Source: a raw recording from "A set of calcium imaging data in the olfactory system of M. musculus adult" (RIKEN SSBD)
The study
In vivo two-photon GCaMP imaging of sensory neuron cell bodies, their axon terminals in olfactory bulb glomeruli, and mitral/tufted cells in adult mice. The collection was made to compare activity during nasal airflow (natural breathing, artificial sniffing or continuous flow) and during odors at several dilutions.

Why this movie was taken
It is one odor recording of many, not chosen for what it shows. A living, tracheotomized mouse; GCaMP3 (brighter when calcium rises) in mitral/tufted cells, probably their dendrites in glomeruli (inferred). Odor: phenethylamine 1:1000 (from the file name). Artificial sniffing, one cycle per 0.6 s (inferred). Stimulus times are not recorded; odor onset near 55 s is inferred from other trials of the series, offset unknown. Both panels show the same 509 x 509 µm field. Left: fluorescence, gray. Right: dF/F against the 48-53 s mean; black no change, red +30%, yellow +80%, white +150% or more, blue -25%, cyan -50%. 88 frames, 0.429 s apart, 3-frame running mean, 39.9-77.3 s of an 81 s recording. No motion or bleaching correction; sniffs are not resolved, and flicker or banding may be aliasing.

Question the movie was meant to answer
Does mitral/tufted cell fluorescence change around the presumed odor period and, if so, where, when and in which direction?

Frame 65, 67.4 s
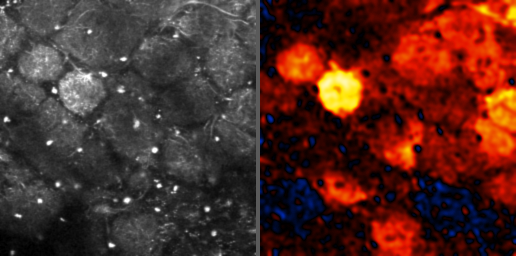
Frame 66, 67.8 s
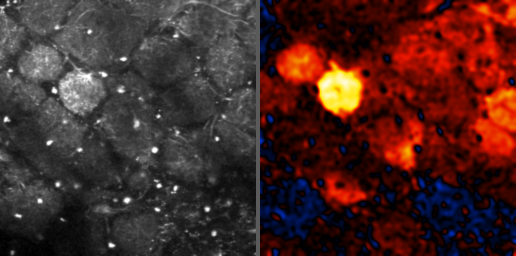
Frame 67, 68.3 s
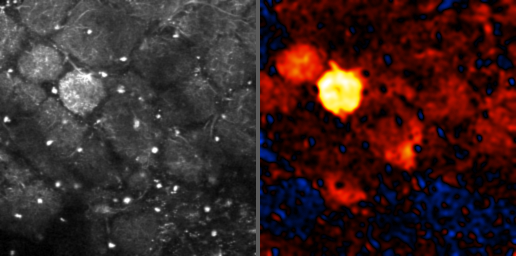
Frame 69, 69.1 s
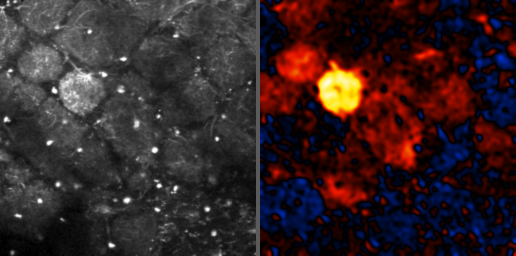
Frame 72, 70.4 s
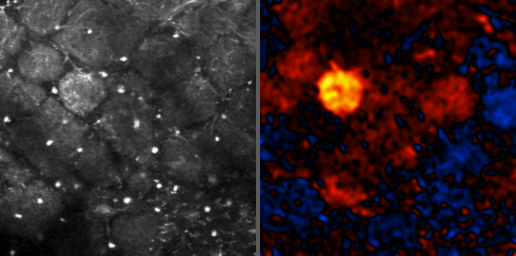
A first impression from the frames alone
Offset time is set by glomerulus identity, not by response size. Frames: the lowest, upper-right and right-edge tufts, which peaked at about +100-130%, lose nearly all excitation between 67.4 and 68.7 s. The central-left tufts stay near +100% at 69.1 s and take until 77.3 s to reach about +5%. The pale left one, which peaked at only about +60%, also outlasts the strong ones. The slow decline exceeds usual GCaMP3 decay. Inference: receptor deactivation, retained amine in mucus over one epithelial zone, or local recurrent excitation could each produce the split. The summary reports it in both sister trials.

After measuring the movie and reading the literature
Some smell glomeruli switch off seconds later
After an odor apparently ends, 9 of 12 clearly responding spots in one patch of mouse olfactory bulb lose half their signal within 2 seconds while the same 3 take about 3 to 4 seconds, in all three recordings; stronger responses do not last longer, but the cause is untested.

The tests that would decide the cause, measured odor, sensory-terminal imaging, other dilutions and other odors, could not be run. The claim is therefore narrow: in one field, for one odor, 3 of 12 clearly responding regions switch off late, in 3 of 3 trials.

Mitral/tufted tufts brightened at about 55 s and most began to fall together near 67 s, so the odor probably ended then (inferred). Nine of twelve regions fell halfway to their final level within 0.4-1.7 s. Centre-left A, pale-left B and a centre wedge J took 2.8-4.3 s. Half-decay maps matched between trials at r 0.93-0.94, and a regular grid, free of hand-placed regions, found slow patches mainly in the same places. Frame averaging blurs all regions equally; drift, clipping and light spread do not explain the split.

The title goes too far. Bigger responses do not last longer, but A, the reader's main example, is the strongest responder once the clipped color scale is bypassed. Its delay may reflect high affinity. The case against size rests on B and J, matched by equally weak but fast H and L. Moreover, with two still weaker regions included, weaker means slower in two of three trials (rho -0.56, -0.54, -0.09).

I first read A's plateau as a second rise. Controls weakened this: pseudo-offsets during odor already give up to 0.12 and 0.22 of the apparent +0.23 and +0.33 in two trials, and many nonresponding patches pass the same threshold. Release from inhibition stays possible, not shown.

I favor lingering sensory drive that differs by glomerulus, about 55%, because receptors differ greatly in phenylethylamine sensitivity (PMC6056506). Against affinity alone, B and J also start late, and late onset accompanies late offset across all twelve (rho 0.82, 0.63, 0.55) and within the nine fast ones (0.86, 0.73, 0.57), though each is not significant in Ph3. Delayed access, local recurrent firing and cell-type mix remain open.

The source paper was not available, and its Fig. S4 may show these trials. The nearest opened paper, PMC8059884, already reports prolonged increases returning slowly after odor offset, differing by glomerulus and odorant and consistent over repeats; PMC4219419 reports slowly decaying mitral cells. What remains new is one phenethylamine example with offset compared to response size. It is a repeatable new case of a known kind.

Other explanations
Local recurrent excitation, persistent mitral firing or a different mitral/tufted mix per glomerulus, without lingering input (about 22%): tails of tau 1.9-3.9 s and published slow mitral beside fast tufted decay (PMC4219419) fit; not separable here.
Delayed mucus access to one epithelial zone (about 15%): fits late-on, late-off B and J and the onset-offset correlation; early-onset A does not fit.
Indicator kinetics, saturation or unequal expression (about 5%): fast regions decay with tau 0.7-1.4 s under identical averaging (one G fit failed), B and J are slow yet weak; A could be partly prolonged.
Processing artefact (about 3%): the 3-frame mean (about 1.3 s window) blurs every region equally and cannot make a 2-3 s difference; 4 um blur spreads too little (halo of A under 6%); clipping distorted A's apparent size, not its offset; the excerpt ends at 77.3 s, before Ph3 A has returned (gray floor +0.38), so late floors are provisional. No motion or bleaching correction, but drift is small.

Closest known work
Nearest: PMC8059884 (opened). Glutamate onto mitral/tufted dendrites: prolonged increases returning slowly after odorant offset, differing between glomeruli for one odorant and between odorants for one glomerulus, consistent over repeats; calcium patterns correlate. Left as new: only this phenethylamine example after a roughly 12 s odor (inferred), with offset compared against response size; 3 slow of 12 in one field. It also shows that the pair, not 'glomerulus identity' alone, sets dynamics.
PMC4219419 (opened): mitral cells heterogeneous, some slow rise and slow decay, occasional off-responses; tufted fast. Cell bodies, not glomeruli.
PMC7073388 (opened): GCaMP3 decay in TAAR3/TAAR4 glomeruli to phenylethylamine and isopentylamine, Pcdh21-Cre included; homologous pairs alike. Non-homologous contrast not seen in passages read.
PMC6056506 (opened): TAAR sensitivities; no decay kinetics seen.
PMC3578271 (opened): off-responses in juxtaglomerular cells.
PMC6397952 (opened): mitral/tufted responses to concentration decrease.
PMC3610170 (opened): offset signals can follow sniff bursts in awake mice; artificial sniffing (inferred) makes that unlikely.
PMC6768483 (opened): sensory glomeruli; passages read had no offset comparison.
PMC3761593 (Patterson 2013): not available; title seen in a reference list.

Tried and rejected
Active rebound as an established finding: withdrawn; pseudo-offset and nonresponding-patch controls gave many false positives. Complete independence from size: narrowed; inverse trend with K and N. Bleed, drift, repeated frames, single bright process in A: rejected. Strong-responses-last-longer rule: not supported in 12 regions or at pixel level (rho with peak -0.12 to -0.26, with pre-offset level -0.05 to +0.14). Weaker fading as predictor: rho 0.25-0.42, not significant. Growth of A and B lags over file number: seen, but G, C and M do not grow and trial order is unsure; not claimed. A small streak inside C (x about 168, y 54) is also slow, probably a separate process. A check failed and was rerun (11); a check opened an unrelated paper by a wrong id.

